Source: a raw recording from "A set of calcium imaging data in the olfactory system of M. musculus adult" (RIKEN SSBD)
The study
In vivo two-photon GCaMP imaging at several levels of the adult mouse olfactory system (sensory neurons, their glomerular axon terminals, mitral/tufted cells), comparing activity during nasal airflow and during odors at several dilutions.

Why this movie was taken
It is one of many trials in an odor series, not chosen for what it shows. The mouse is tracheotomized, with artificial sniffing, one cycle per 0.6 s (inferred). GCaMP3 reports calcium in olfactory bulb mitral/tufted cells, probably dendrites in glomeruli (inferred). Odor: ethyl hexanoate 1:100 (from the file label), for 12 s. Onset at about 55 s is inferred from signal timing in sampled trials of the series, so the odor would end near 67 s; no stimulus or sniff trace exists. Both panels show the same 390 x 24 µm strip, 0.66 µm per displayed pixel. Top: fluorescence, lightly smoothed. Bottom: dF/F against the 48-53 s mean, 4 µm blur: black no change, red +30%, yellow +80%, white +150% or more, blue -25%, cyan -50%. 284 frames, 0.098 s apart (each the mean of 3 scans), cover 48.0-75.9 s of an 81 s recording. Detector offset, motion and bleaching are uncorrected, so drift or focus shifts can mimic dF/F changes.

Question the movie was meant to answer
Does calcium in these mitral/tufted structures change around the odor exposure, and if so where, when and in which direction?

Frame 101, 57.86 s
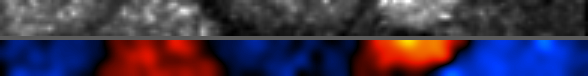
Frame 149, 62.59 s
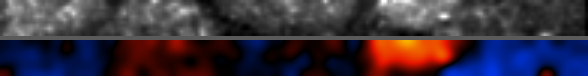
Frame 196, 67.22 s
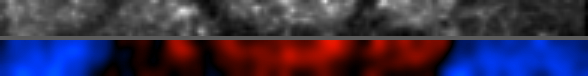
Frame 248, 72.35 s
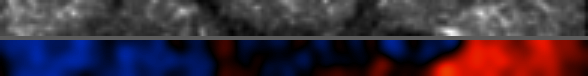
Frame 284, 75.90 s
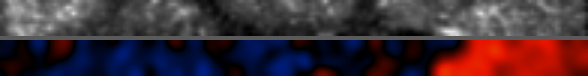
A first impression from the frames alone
Suppressed tufts overshoot and stay high throughout the remaining recording. Seen: tissue held about 15-20% below its mean during odor crosses it near 69 s and remains raised, often near +20%, until 75.9 s, while the adjoining unit stays slightly below baseline. Inference: roughly 7 s is long for a brief rebound burst; prolonged disinhibition, recovered and potentiated sensory drive, or an intrinsic plateau are possible. The recording stops before it ends, so its duration is unknown. A local focus change remains a real alternative because no reference channel exists.

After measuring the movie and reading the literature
Silenced smell unit stays overactive after odor ends
In four of four trials from one mouse and one field, a patch of smell-circuit tissue that an odor had quietened became brighter than before about two seconds after the odor should have ended and stayed so until the movie stopped; the cause is untested.

Untested first: there was no blank trial, other dilution, reference channel or stimulus trace, so the cause of what follows is inferred.

In the mouse olfactory bulb, dendrites of mitral and tufted cells gather in glomeruli, each driven by one receptor type. This strip shows several such units around a 12 s pulse of ethyl hexanoate. The first reader saw the far-right tissue, suppressed during odor, overshoot afterwards and stay high.

The pixels confirm it. In the dF/F panel the unit averages -17.8% during odor and +16.1% from 70 to 75.9 s, crossing baseline at 69.1 s without decay. The sequence occurs in four of four trials, but these are one unit in one field. A bright body at the border follows it (r 0.98) but lies on the strip's edge.

Focus or drift is an unlikely cause. After registration the rise persists, texture is kept (r 0.96 or more), all thirds brighten and dark gaps barely change. A trial with about 2 um of drift gives the same result. A purely local axial movement cannot be excluded. Averaging and display scaling cannot create a rise in one unit, though the black level changes its size, and the excerpt hides anything before 48 s.

Rebound is not general. Unit A, also suppressed, dips further and only recovers. C shows an off-response. D, strongly excited, ends near baseline.

The sniff rhythm narrows the mechanism without settling it. Odor cuts the unit's 1.67 Hz modulation to under half and shifts its phase; afterwards phase returns to within 15 degrees. In four of four trials the post-odor trough lies above the pre-odor peak, so the whole cycle is lifted. Pooled amplitude is 1.07 times its former value (CI 0.97-1.20). This is below the 1.35 expected if modulation scaled with the gray mean, but compatible with the 1.15 expected from the unsubtracted panel mean. The unknown detector offset decides, so a tonic pedestal is favoured, not shown.

Two causes remain close. One is prolonged disinhibition or rebound. The other is residual odor: the unit is briefly excited at onset in all four trials, as a sensitive non-monotonic glomerulus might be (PMC11908152), so falling concentration could re-excite it. An already depressed baseline is also possible. Lower dilutions and blank trials would decide.

Off-responses in bulb output cells are known (PMC4219419, a check, the nearest opened; rebound cited in PMC8127944). What is left as new is the long duration after suppression with the rhythm restored, not found in the passages read. The probable source paper (Iwata et al. 2017, inferred) could not be opened, so it may plot this. I score it a robust new case of a known kind.

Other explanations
1. Residual odor on a sensitive, non-monotonic unit (about 35%). For: G is briefly excited at onset in 4/4 trials, as if low concentration excites and high concentration suppresses; such glomeruli exist (PMC11908152). Against: no decay by 75.9 s. Untested: weaker dilutions.
2. Recovered or potentiated airflow drive (about 10%). For: sniff modulation recovers after suppression, and proportional scaling is not excluded if the panel mean is the right reference. Against: amplitude ratio only 1.07.
3. Baseline at 48-53 s already depressed, so the rise is a return (about 10%). Against: baseline slope near zero (-0.004 to +0.005/s). Untested: nothing before 48 s was seen.
4. Focus, drift, bleaching or display (about 5%). Against: controls above; bleaching lowers signal; saturation about 0.03%. A very local axial shift is not excluded. For: the left side of the field changes texture (NCC dips in odor and near 68 s) and drifts up to about 3 um in trial 18.
5. Glial or haemodynamic signal (<5%). Against: large amplitude, confined to the unit; no direct test.

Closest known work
Nearest, PMC4219419 (opened): mitral cells occasionally show off-responses; none in almost 1000 external tufted cell-odor pairs. Same: post-odor increase in bulb output cells. Left as new: a rise lasting >=6 s in a unit suppressed by the odor, with the sniff rhythm back near its former amplitude and phase.
PMC3578271 (opened): juxtaglomerular OFF cells with a transient rise at offset, and separate INHIBITED cells. Differs: cell class, transient.
PMC8127944 (opened): cites Cavarretta 2018 for inhibition inducing excitatory rebound in tufted cells and allows 1 s. Differs: duration.
PMC11908152 (opened): non-monotonic glomeruli, basis of the residual-odor rival. Differs: no post-odor plateau in passages read.
PMC8059884 (opened): suppressed M/T calcium matches suppressed glutamate input; some increases return slowly after offset. Differs: no overshoot in passages read.
PMC3610170 (opened): awake offset responses from sniff bursts. Differs: here modulation stays near 1.67 Hz.
Opened by keyword, nothing matching: PMC5719977 (16, 37), PMC8275716 (34), PMC10157098 (35), PMC8474650 (36), PMC4672005 (31), PMC6597857 (19).
Abstract only: PMC4585128 (habituation).

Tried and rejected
Frame or focus artefact: registration, texture regression, dark gaps and neighbouring units; not supported. Amplified sniff drive: disfavoured but not excluded (pooled ratio 1.07, CI 0.97-1.20, against 1.35 or 1.15 expected). Rebound in all suppressed units: rejected; unit A, suppressed 5-20% in odor, dips further (about -23 to -40%) and then only recovers. Neighbour D consistently below baseline: rejected, main movie only. Scaling with preceding suppression: not tested, four trials at one dilution are too few.
Could processing have made it? The three-scan averaging, smoothing and fixed contrast act equally before and after and cannot create a rise in one unit; the black level and F0 choice change its size (about 16% versus 39%); the excerpt hides anything before 48 s and after 75.9 s.

